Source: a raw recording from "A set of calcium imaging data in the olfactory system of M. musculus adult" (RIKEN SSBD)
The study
In vivo two-photon GCaMP imaging of the adult mouse olfactory system (sensory neurons, their axon terminals in bulb glomeruli, and mitral/tufted cells), comparing activity during nasal airflow and during odors.

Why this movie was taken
It is one of several repeated trials of one field (posterior3) at different airflow rates; this is rate 50 (probably mL/min), trial 3. GCaMP (variant not recorded) is in olfactory sensory neuron axon terminals in glomeruli of a living mouse. Both panels show the same 509 x 509 µm field, 1.99 µm per pixel. Left: fluorescence in gray, fixed contrast, lightly smoothed. Right: dF/F against the mean of 0-9 s, blurred: black no change, red +12%, yellow +32%, white +60% or more, blue -10%, cyan -20%. 104 frames, 0.429 s apart, 3-frame running mean, 0.0 to 44.2 s of a 45 s recording. Stimulus times are not recorded; onset near 13 s is only inferred from sampled trials of the series, and the end is unknown. No motion or bleaching correction; detector offset not subtracted. The scan is too slow to resolve sniffs; fast flicker or banding may be aliasing. The recording was not chosen for its content and may be uneventful.

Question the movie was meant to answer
Does fluorescence in these glomeruli change during airflow at this rate, and if so where, when and in which direction?

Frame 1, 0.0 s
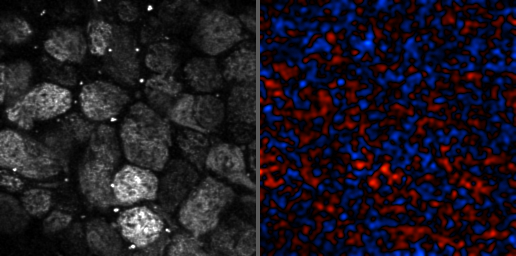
Olfactory sensory neuron axons end here in the glomeruli of the olfactory bulb, the rounded, close-packed neuropil units mostly 60-110 µm across. From other work, each glomerulus gathers axons from neurons expressing one odorant receptor, and there they release glutamate onto mitral, tufted and periglomerular cells. Only the sensory axons carry GCaMP, so the darker seams between glomeruli are probably unlabelled juxtaglomerular cells, glia and vessels. When spikes invade the terminals, calcium entering through voltage-gated channels drives release and brightens GCaMP; presynaptic inhibition through GABA-B and D2 receptors can restrain that entry.

The experiment asks whether airflow alone engages this input. Many sensory neurons are known to respond to mechanical pressure as well as odorants, and airflow could also carry trace odors, so a response would not by itself identify the cause.

The terminals now appear to be at rest. Relative to the 0-9 s mean, small rises and dips are mixed at a scale finer than a glomerulus, and no glomerulus changes as a unit, which fits photon noise better than coordinated input. Two adjacent glomeruli have the highest resting fluorescence, but this may reflect denser axons, stronger expression or higher resting calcium, and does not show that they are active.

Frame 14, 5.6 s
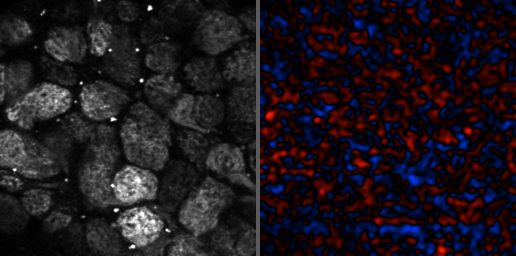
The sensory terminals stay at rest through these 5.6 s: no glomerulus brightens or dims as a unit, and resting fluorescence keeps the same ranking, with the two adjacent bright glomeruli still brightest. Local rises and dips of roughly 10% do not persist. Near the border between the upper bright glomerulus and its dim neighbour, a small rise at 3.9 s gives way to a dip by 5.6 s, as expected where few photons make fractional noise large. The thin horizontal bands low in the field cross glomerular borders, so they fit scanning or slight tissue movement better than receptor-specific input.

Rest need not mean silence. From other work, olfactory sensory neurons fire spontaneously; if the many axons converging on a glomerulus fire out of step, their calcium transients would probably blur into steady fluorescence. A shared drive should instead lift a whole glomerulus together. This interval lies within the 0-9 s reference, so values near zero are partly built in, but a strong transient would still stand out.

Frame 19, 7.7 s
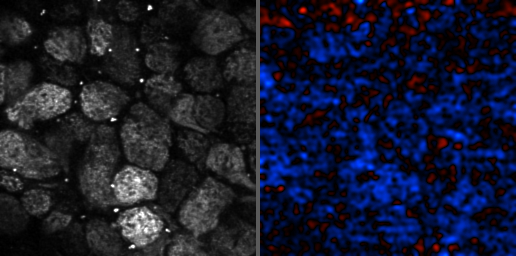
The sensory terminals dim slightly together over this interval, before the inferred airflow onset. From about 6.9 s, small dips begin to outnumber rises, and by 7.7 s many glomeruli sit about 2-6% below their 0-9 s mean, more than the earlier mixed noise. The dip crosses glomerular borders, so input through one receptor type is unlikely to explain it. It is larger in brighter glomeruli and under 1% in the seams, as expected of a shared, roughly proportional loss over an unsubtracted offset. Resting fluorescence keeps its ranking.

A brief lull in firing shared by many sensory neurons, perhaps a pause in breathing, could lower terminal calcium everywhere, as could widespread presynaptic inhibition. However, the field's upper edge rises slightly while the rest falls, and fine horizontal bands run through the dip. A small tilt or axial shift of the bulb, perhaps with breathing or blood-volume change, therefore seems at least as likely; sideways displacement stays near 0.2 µm, too little to dim whole glomeruli. The running mean smears the onset, and whether the dip recovers will help: bleaching alone should not reverse.

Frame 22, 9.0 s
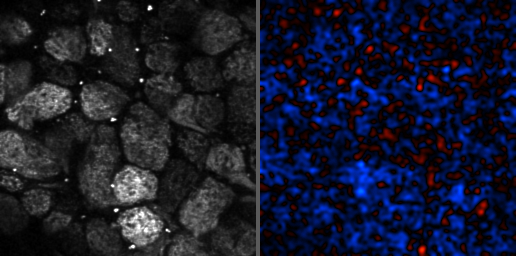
The sensory terminals partly recover from the shared dip, with still no sign of coordinated input. By 9.0 s small rises are again scattered among the dips, especially through the upper and middle field, although dips of several percent still predominate lower down. Partial reversal argues against bleaching as the sole cause. The rise along the upper edge fades as the dip eases, and these opposite changes relaxing together fit a small tissue shift settling back better than a general lull in firing, though a lull could also reverse.

The clearest remaining dip covers the lower part of an elongated dim glomerulus and spreads into the brighter of its neighbours above the other bright glomerulus. It has persisted since 7.7 s, longer than the running mean alone would explain, but it straddles their border and fills neither, so reduced input through one receptor type is a poor fit. Resting fluorescence looks unchanged.

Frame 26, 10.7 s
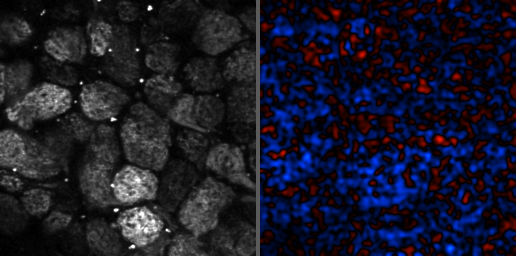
The sensory terminals still show no coordinated airflow-like response, though these frames fall outside the 0-9 s reference and a sustained change would no longer be partly averaged into the baseline. The dip eases further, leaving rises and dips more evenly mixed by 10.3 s, then partly returns through the lower-middle field at 10.7 s. This rebound weakens steady bleaching as its main cause.

The dip in the elongated dim glomerulus gives way to one over much of the upper bright glomerulus. The latter also extends into neighbouring neuropil, so it is not clearly a loss of calcium in one receptor's axons. Just above it, a weak rise forms a horizontal band across several glomeruli, strengthening at 10.3-10.7 s. Such neighbouring opposite changes probably reflect small tissue movements, perhaps with breathing or pulse sampled by the slow scan. A brief drop in terminal firing remains possible, but would need to persist within glomerular borders to be convincing.

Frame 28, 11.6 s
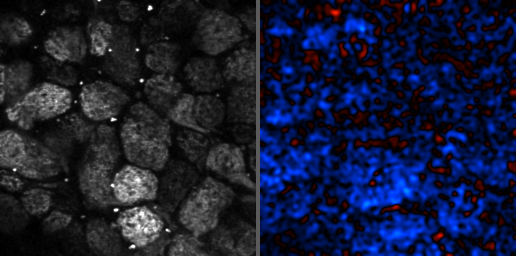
The sensory terminals dim together again, a little more deeply and widely than at 7.7 s, still before the inferred airflow onset. The dip strengthens through the lower-middle field by 11.2 s, and by 11.6 s many glomeruli sit about 2-8% below baseline. The two brightest glomeruli average about 7% down, the lower part of the elongated one about 6%, and a small glomerulus at the left margin about 8%. No glomerulus brightens as a unit.

Edges argue for movement: from 11.2 s a thin rise persists along the seam between the two bright glomeruli while both interiors dip, as if the lower one's rim had shifted into the seam. The tissue there is displaced by only about 0.2-0.3 µm, enough for a thin edge but not for dimming whole interiors. In a small bright glomerulus near the upper edge, the top dips while the lower part stays near or slightly above baseline.

A shared lull in firing, presynaptic inhibition, an axial shift or greater blood absorption could add the broad dimming, but only movement readily produces these paired edges. Because the dip began earlier and fluctuates, any later decrease should not automatically be credited to airflow.

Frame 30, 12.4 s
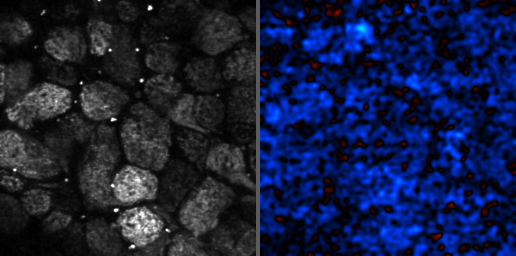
The sensory terminals dim more evenly across the field, still just before the inferred airflow onset. Upper glomeruli that had mixed rises and dips at 11.6 s now mostly join the decrease, while the upper bright glomerulus no longer deepens. No glomerulus brightens as a unit.

The thin rise between the two bright glomeruli breaks up at 12.0 s and is almost gone by 12.4 s, so the slight sideways shift it suggested has relaxed. Since the dimming outlasts it, sideways movement is a weak explanation. The loss scales with resting brightness, from about 6% in the brightest glomeruli to 3% in dim neuropil and little more than 1% in the seams. That favours a shared proportional loss over a receptor-specific change: an axial shift, greater blood absorption, or a general fall in terminal calcium from less firing or presynaptic inhibition. Repeats of this trial show the fluctuation weakly or not at all, so it is unlikely to be locked to the stimulus.

The small bright glomerulus near the upper edge dips most, averaging about 13% in its upper part. A curved dip also persists in a small dim glomerulus right of centre. Both are partial, so local movement still fits better than silencing of one receptor's axons.

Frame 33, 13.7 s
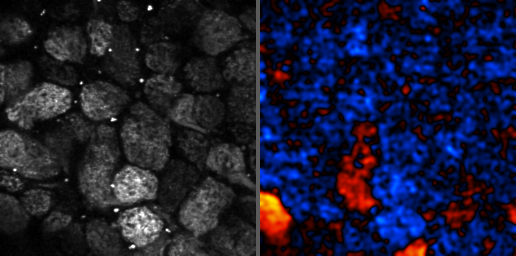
Sensory axons now drive the first coordinated calcium rises of the trial, and only in a few glomeruli, so this looks like the start of receptor-selective input near the inferred airflow onset. The dim glomerulus in the lower left corner leads, rising by about 10% at 13.3 s and to about 20% by 13.7 s. By then the elongated dim glomerulus beside the upper bright one has turned from a 5% dip to a 5-7% rise along most of its length, and glomeruli at the bottom edge and the right margin are about 13% and 7% up. A weaker, patchy rise begins in the lower part of the large glomerulus at lower right.

The first two rises follow glomerular outlines without paired dips, so movement explains them poorly. More likely, many axons of one receptor type began firing together and calcium entered their terminals. In other work, airflow recruits sensory axons in about half of glomeruli, with strengths that differ between them [PMC13116878]. Pressure and odorants both act through the cAMP cascade in these neurons, so the cause stays open.

The two brightest glomeruli remain about 7% dimmed, little changed from before: resting brightness does not predict recruitment. Their dip predates the rises, so it is not yet evidence of airflow-evoked inhibition.

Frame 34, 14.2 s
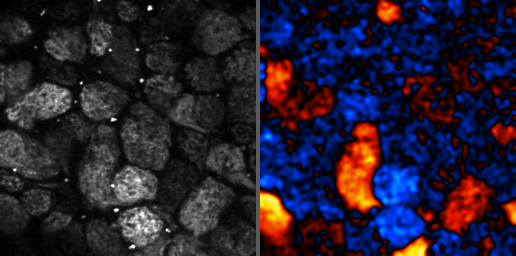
Sensory input now spreads to more glomeruli, with different strengths and apparent start times, as expected if receptor types differ in sensitivity to one common stimulus. The elongated dim glomerulus climbs from 5-7% to about 14-19%, with brighter patches, and the lower-left and bottom-edge ones reach about 27%. The large glomerulus at lower right now nearly fills its outline at about 9%. A small one at the top edge and glomeruli at both side margins join at 15-18%, with weaker, patchy rises in the bright glomerulus at left and neuropil right of centre. The running mean blurs these onsets by about a frame.

The two brightest glomeruli dim to roughly 10% below baseline, now filling their own outlines while tissue around them stays near baseline. A real fall in terminal calcium, from reduced spontaneous firing or presynaptic inhibition, is therefore now more plausible than it was at the onset. The earlier drift still contributes, and the unsubtracted offset may exaggerate the contrast with dim tissue.

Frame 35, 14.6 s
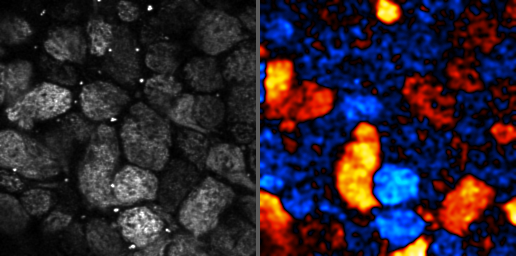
Sensory input strengthens in most recruited glomeruli while calcium probably falls in a few others, so the response is becoming bidirectional. The small top-edge glomerulus is now the strongest, at about 38%, followed by the bottom-edge one (34%), a right-margin one (30%), the left-margin one (27%) and the elongated one (23-31%). The bright glomerulus at left, patchy at 14.2 s, now fills most of its outline at about 10%, so strong resting fluorescence does not preclude recruitment. Weaker rises organize into several glomeruli at upper right. The lower-left glomerulus, first to respond, slips from about 27% to 18%; its axons may already be adapting or following breathing, but one frame cannot settle this.

The upper of the two brightest glomeruli deepens to about 16% below baseline and the lower to 12%. The bright glomerulus above the elongated one now dips about 8% across much of its area. Deepening within glomerular outlines, while other bright tissue rises, weakens a global focal shift. Fewer spontaneous spikes or presynaptic inhibition recruited by active neighbours could each lower terminal calcium; this recording cannot separate them.

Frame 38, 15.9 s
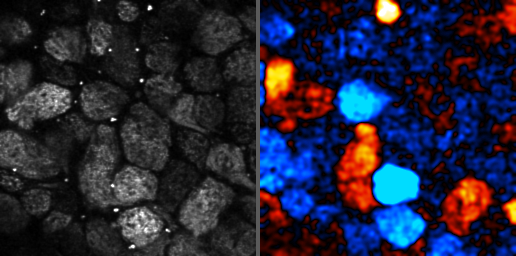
The sensory input is now pulling apart: most excited terminals lose calcium while suppressed ones fall further. The elongated glomerulus declines from roughly 24-33% at 15.0 s to 11-22%, the bottom-edge one returns almost to baseline, and the lower-left one fades to about 4%. By contrast, the top-edge glomerulus has climbed to about 56% and the left-margin one largely holds near 30%. Such differences probably reflect receptor-specific adaptation, although presynaptic inhibition could also curb calcium entry.

The upper of the two brightest glomeruli falls fastest, from about 7% below baseline at 13.7 s to an estimated 28% below, past the display limit. The bright glomerulus above the elongated one starts later and reaches about 20%, and the lower bright one about 16%. Shallower, bounded falls of 8-15% appear in several glomeruli along the left side. These sharply bounded decreases strongly favour a real calcium fall over movement. They imply calcium at rest that can be lost, probably from spontaneous firing, which other work puts at 0-7 Hz [PMC13116878]. Lateral inhibition remains possible, but the large glomerulus bordering the elongated one barely dips, so proximity to active terminals alone does not explain it. Airflow may instead reduce firing in the nose.

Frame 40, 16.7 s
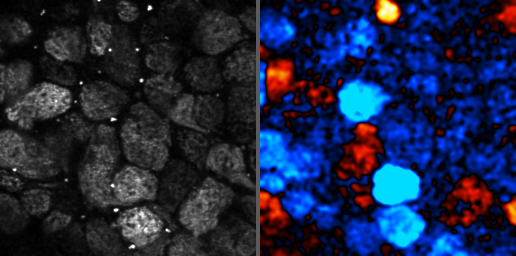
The excited sensory terminals keep losing calcium while suppression deepens and spreads, so the two responses follow different time courses. The elongated glomerulus falls to roughly 10%, with its lower end near baseline. The left-margin and lower-right glomeruli drop to about 15% and 4%, while the top-edge one stays strongest at about 46%. Adapting cAMP-cascade signaling, fewer spikes or presynaptic inhibition could each cause this, and airflow may or may not still be on. The lower-left glomerulus recovers slightly, from 4% to 8%.

The bright glomerulus above the elongated one is now an estimated 24% below baseline, and the upper of the two brightest about 32%; the lower one is 17% down. Suppression outlasting its neighbours' peak fits reduced firing in the nose, but slow GABA-B inhibition could also persist. Falls of 11-14% now fill other glomeruli: the small bright one near the upper edge, one at upper left, the large one and a small one at the left side, and one at the bottom edge. The seams change by only about 1%, so these are probably calcium decreases in further receptor types, although a little shared dimming may add to them.

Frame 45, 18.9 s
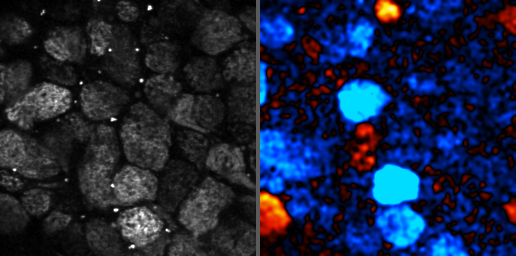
Most excited sensory terminals return toward rest while the suppressed ones stay low, so suppression is outlasting much of the excitation. The left-margin glomerulus drops from about 15% to near baseline by 18.0 s, the large one at lower right also returns there, and the top-edge one slips to about 30-34%. In the elongated glomerulus, only the upper part stays about 8% up. The bottom-edge responder and the lower-right one slip a few percent below rest.

The lower-left glomerulus instead rises again, to about 11% by 17.6 s and 16% by 18.9 s. Its axons therefore show an early rise, a sag and a second rise. Simple adaptation would not produce that; renewed receptor drive or relief from presynaptic inhibition might.

The two most suppressed glomeruli level off at an estimated 33% and 26% below baseline, and the lower bright one at about 15%. Such a plateau, steady while neighbours change, is poorly explained by shared dimming and leaves a sustained fall in tonic firing or slow presynaptic inhibition more likely.

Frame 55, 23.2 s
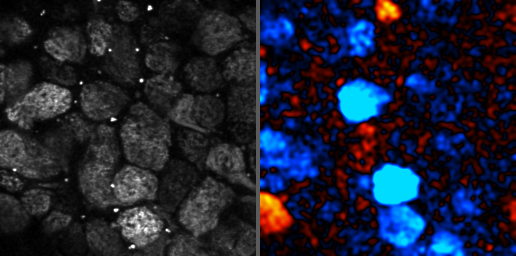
The sensory terminals settle into a sustained two-way pattern, with a few glomeruli held above rest and many held below. The top-edge glomerulus stays up, sagging from about 34% to 18% near 21 s and recovering to 25%, and the lower-left one stays about 16-19% up. Holding for over 4 s, longer than typical GCaMP decay, suggests their axons are still being driven, though the airflow's end is unknown. The elongated glomerulus keeps only a weak, patchy rise near 5%, so its axons adapt more or are restrained more.

The two most suppressed glomeruli hold a plateau, an estimated 31-34% and about 26% below baseline, neither deepening nor clearly recovering. Weaker decreases of about 9-17% persist in the lower bright glomerulus, the small bright one near the upper edge, at upper left, in the large left-side glomerulus and at the bottom edge. Two small glomeruli beside the lower-left responder, down about 7 and 12% at first, already creep back. Sustained loss of tonic firing fits the plateaus, but lasting presynaptic inhibition remains possible.

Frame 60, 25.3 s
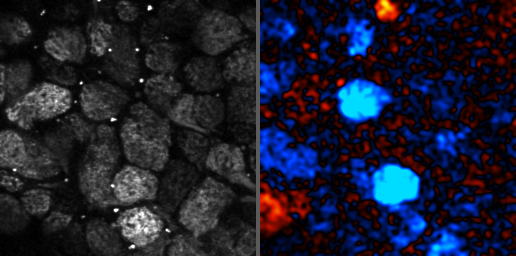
The sensory terminals begin relaxing toward rest from both directions, turning within about a second of 24 s. Calcium in the lower-left glomerulus falls from about 19% to 9% above baseline, and the elongated glomerulus loses its last weak rise. The top-edge glomerulus first climbs to about 32% at 24.0 s, then drops to 20% by 25.3 s. Meanwhile the lower of the two brightest glomeruli recovers from about 14% to 5% below baseline, and the upper-left dip shrinks. So the two-way pattern at 23.2 s depended on a drive that has now changed.

Opposite changes converging on baseline are hard to explain by bleaching or one focal shift. Their shared turning point probably marks the end of airflow, after which receptor drive wanes and spontaneous firing returns, although easing presynaptic inhibition would look similar. The two most suppressed glomeruli also start back, from an estimated 31% and 26% below baseline to about 24% and 22%, more slowly than the lower bright one. Recovery speed therefore differs between receptor types.

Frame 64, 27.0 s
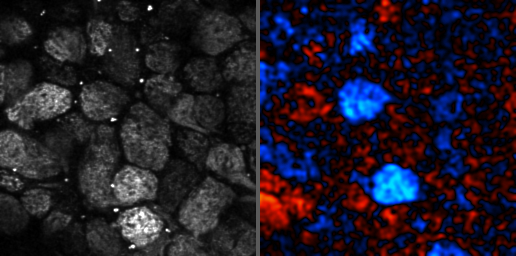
The sensory terminals now relax together from both extremes, as expected if the airflow drive has recently ended. Calcium in the top-edge glomerulus, already falling, drops from about 20% at 25.3 s to 6% by 27.0 s. Over the same interval the bright glomerulus above the elongated one recovers from about 22% to 12% below baseline, the upper of the two brightest from about 24% to 16%, and the lower one reaches baseline. The top-edge fall, most of it within 2 s, is quick enough to be mostly calcium clearance and GCaMP decay after spiking drops. The slower climb probably reflects returning spontaneous firing, though easing GABA-B inhibition would look alike.

Some terminals overshoot. Two small glomeruli beside the lower-left responder, which had been suppressed by roughly 10-15% early in the response, now rise to about 8% above baseline. The lower-left glomerulus itself stops falling and holds near 9%. A weak rise of about 4% also organizes in the bright glomerulus at left. A rise that follows suppression fits rebound firing or relief from inhibition better than a fresh stimulus. The large left-side dip fragments.

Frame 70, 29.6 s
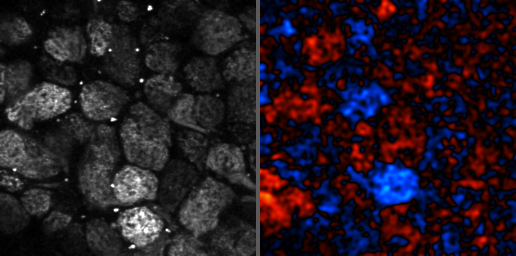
The suppressed sensory terminals keep regaining calcium, while a few others rise modestly above rest. The bright glomerulus above the elongated one recovers to about 6% below baseline by 29.6 s. The upper of the two brightest climbs from 16% to about 11% below, and the bottom-edge dip nearly disappears. Recovery over seconds is slower than GCaMP's usual rise, so it probably follows gradually returning spontaneous firing or easing GABA-B inhibition.

The weak rise in the bright glomerulus at left fills more of its outline and averages about 7% at 28.8 s before softening. A second glomerulus above it, toward the upper left, follows from 28.3 s at about 5-7%, and the large one beside the elongated glomerulus rises faintly. The two small glomeruli beside the lower-left responder stay about 7-11% above rest. Having been suppressed during the response, they are best explained by rebound firing or lifted inhibition; for the others, a delayed response to lingering odor is also possible.

The lower-left glomerulus holds at about 8-10%, and the top-edge one at 7-9%, so relaxation is incomplete: some receptor drive or slow calcium clearance may persist.

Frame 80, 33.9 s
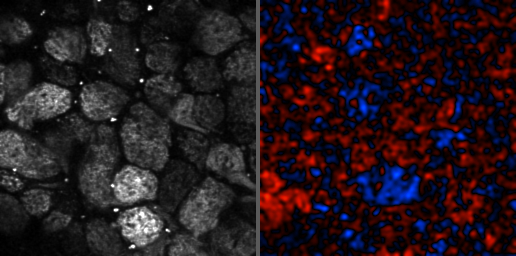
The sensory terminals continue back toward rest, with suppression lifting slowly and small rises persisting. The upper of the two brightest glomeruli recovers from about 11% below baseline to 5% by about 32 s, then gains little. The bright one above the elongated glomerulus comes within about 2-3% of baseline. Gradually returning spontaneous firing fits this, as does fading presynaptic inhibition.

Weak rises of about 3-6% persist in the bright glomerulus at left and in the one above it, growing patchier without clearly fading. The lower-left terminals settle at about 6-7% up, while the two previously suppressed glomeruli beside them still sit about 7-11% above rest. So the elevated patch in that corner is no longer a single receptor's response: lingering drive or slow calcium clearance may hold the first, and rebound above their former level the others.

From 32.6 s, faint rises spread across much of the field, about 1-2% in glomeruli and less in the seams. A small focal or blood-absorption change may therefore contribute to the apparent recovery.

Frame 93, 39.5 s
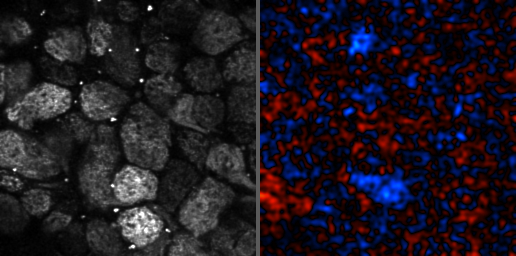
The sensory terminals hover near rest, fluctuating rather than completing a smooth recovery. The upper of the two brightest glomeruli stays about 5% below baseline until 36 s, nearly reaches baseline by 37.8 s, then dips again to about 6% by 39.5 s. This second dip spares part of the glomerulus and spreads into the elongated one, much like the fluctuations before airflow, so slight tissue movement may contribute alongside unsteady spontaneous firing. It is not clearly renewed suppression.

The small bright glomerulus near the upper edge keeps a compact dip, about 5% in its upper part and 10% in its lower part by 39.5 s. It fell 12-16% during the response and never fully recovered, so lower tonic firing could persist there, but it also dipped before airflow, so slow local drift remains possible.

The lower-left glomerulus and its two small neighbours stay about 6-8% up for most of the interval, then become patchier, at 4-7%. Lingering drive, rebound firing or slowly recovering resting calcium could sustain this. Weak rises of 3-6% in the bright glomerulus at left and the one above it last until about 38.6 s.

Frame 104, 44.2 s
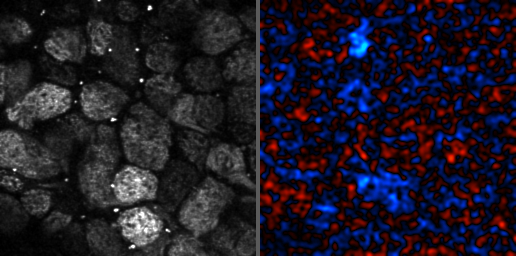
The sensory terminals end the trial near rest but not fully reset, with no new coordinated input. The lower-left rise, about 5% until 42.5 s and similar in its two small neighbours, weakens to 2-4% by 44.2 s, as expected if residual drive fades or resting calcium slowly recovers. The weak rise in the bright glomerulus at left also goes by 43.3 s.

The dip around the upper of the two brightest glomeruli fluctuates between about 1 and 5%, yet it still straddles the elongated one, so incomplete recovery of tonic firing and tissue displacement both remain possible. The compact dip in the small bright glomerulus near the upper edge instead deepens, reaching about 15% in its lower part; drift looks likelier than late suppression. Brief rises at the top and bottom edges around 42 s fill only spots within glomeruli and probably reflect movement.

Overall, fluorescence changed from about 13 s: selected glomeruli rose, others fell, and from about 24 s most relaxed toward baseline, a few overshooting it. Whether pressure, odor or presynaptic inhibition caused each change remains unresolved.

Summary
Olfactory sensory axons converge by receptor type into glomeruli, where spike-driven calcium entry triggers glutamate release and brightens GCaMP. Until about 12.4 s the terminals showed no coordinated input, only noise and a shared dimming of a few percent that scaled with brightness; its cause is open. From 13.3 s selected glomeruli rose, beginning at lower left. By 14.6-15.9 s the elongated, margin, bottom-edge and top-edge glomeruli averaged roughly 25-56% above baseline at their peaks, while others fell. The upper of the two brightest dropped about 33%, the bright one above the elongated glomerulus about 26%, and at least six others by roughly 10-17%. These falls imply calcium at rest that could be reduced, probably from spontaneous firing.

Most excitation faded by about 18-19 s, but the top-edge and lower-left glomeruli stayed up and suppression held a plateau. Around 24 s both extremes turned back toward rest, probably because airflow ended. The deepest suppression was half recovered near 27 s and within about 5% of baseline by 32 s. Two small glomeruli beside the lower-left responder, suppressed earlier, overshot to about 7-11% above rest. The trial ended near rest, with weak lower-left rises and small, ambiguous dips remaining.

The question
Yes: fluorescence changes in both directions, in selected glomeruli. Frames at 0.0 and 11.6 s show no bounded response; by 13.7 s a few glomeruli rise, and 15.9 s shows strong rises beside strong falls. At 25.3 s both are relaxing, with the two deepest falls still clear; by 44.2 s most have gone.

The movie answers where, when and in which direction clearly for the large changes. Stimulus times are missing, but three repeats at this rate show largely the same rises and falls, starting near 13 s, and both they and a rate-300 trial turn near 24 s. The changes are therefore probably locked to airflow, while the dimming before onset differs between repeats and probably is not. The display hides falls beyond 20%, so the deepest values are estimates from the fluorescence itself. Dim glomeruli are underestimated because the detector offset remains. Pressure cannot be separated from trace odor.

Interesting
1. Suppression outlasts most excitation, holds a plateau and recovers over seconds from about 24 s. Airflow may reduce tonic firing in some receptor types, or engage presynaptic inhibition through GABA-B and D2 receptors [PMC7304284]. I am confident of the fall, which the repeats also show, but not of its cause. Antagonists in the bulb, combined with imaging of sensory cell bodies in the nose, where bulbar inhibition should not reach [PMC7335155], could separate these.

2. The lower-left glomerulus rises early to about 27%, sags to 4%, rises again to 16-19%, then falls after 24 s to a small residue. A sag also occurs in one repeat but hardly in the other two, and in one trial at rate 300 the same glomerulus falls by at least 20%. Its receptor's response may change sign with flow, or reflect a mixture of drive and inhibition; one trial at that rate cannot establish it. Graded flow with filtered air and recorded breathing would test it.

3. The excited elongated glomerulus directly borders a strongly suppressed one, while its large neighbour barely dips at 15.9-16.7 s. Receptor identity, or selective rather than distance-based inhibition, may set the response's sign. I am confident of the pattern, which recurs in the repeats, and unsure of the mechanism. Identifying the receptors, then activating one glomerulus optogenetically while imaging its neighbours, would help.

4. Two small suppressed glomeruli rebound above baseline after about 25 s, and one of them overshoots in every repeat. This fits rebound firing or lifted inhibition better than lingering odor. I am fairly confident of the overshoot. Varying the airflow's duration would show whether the rebound follows its end.

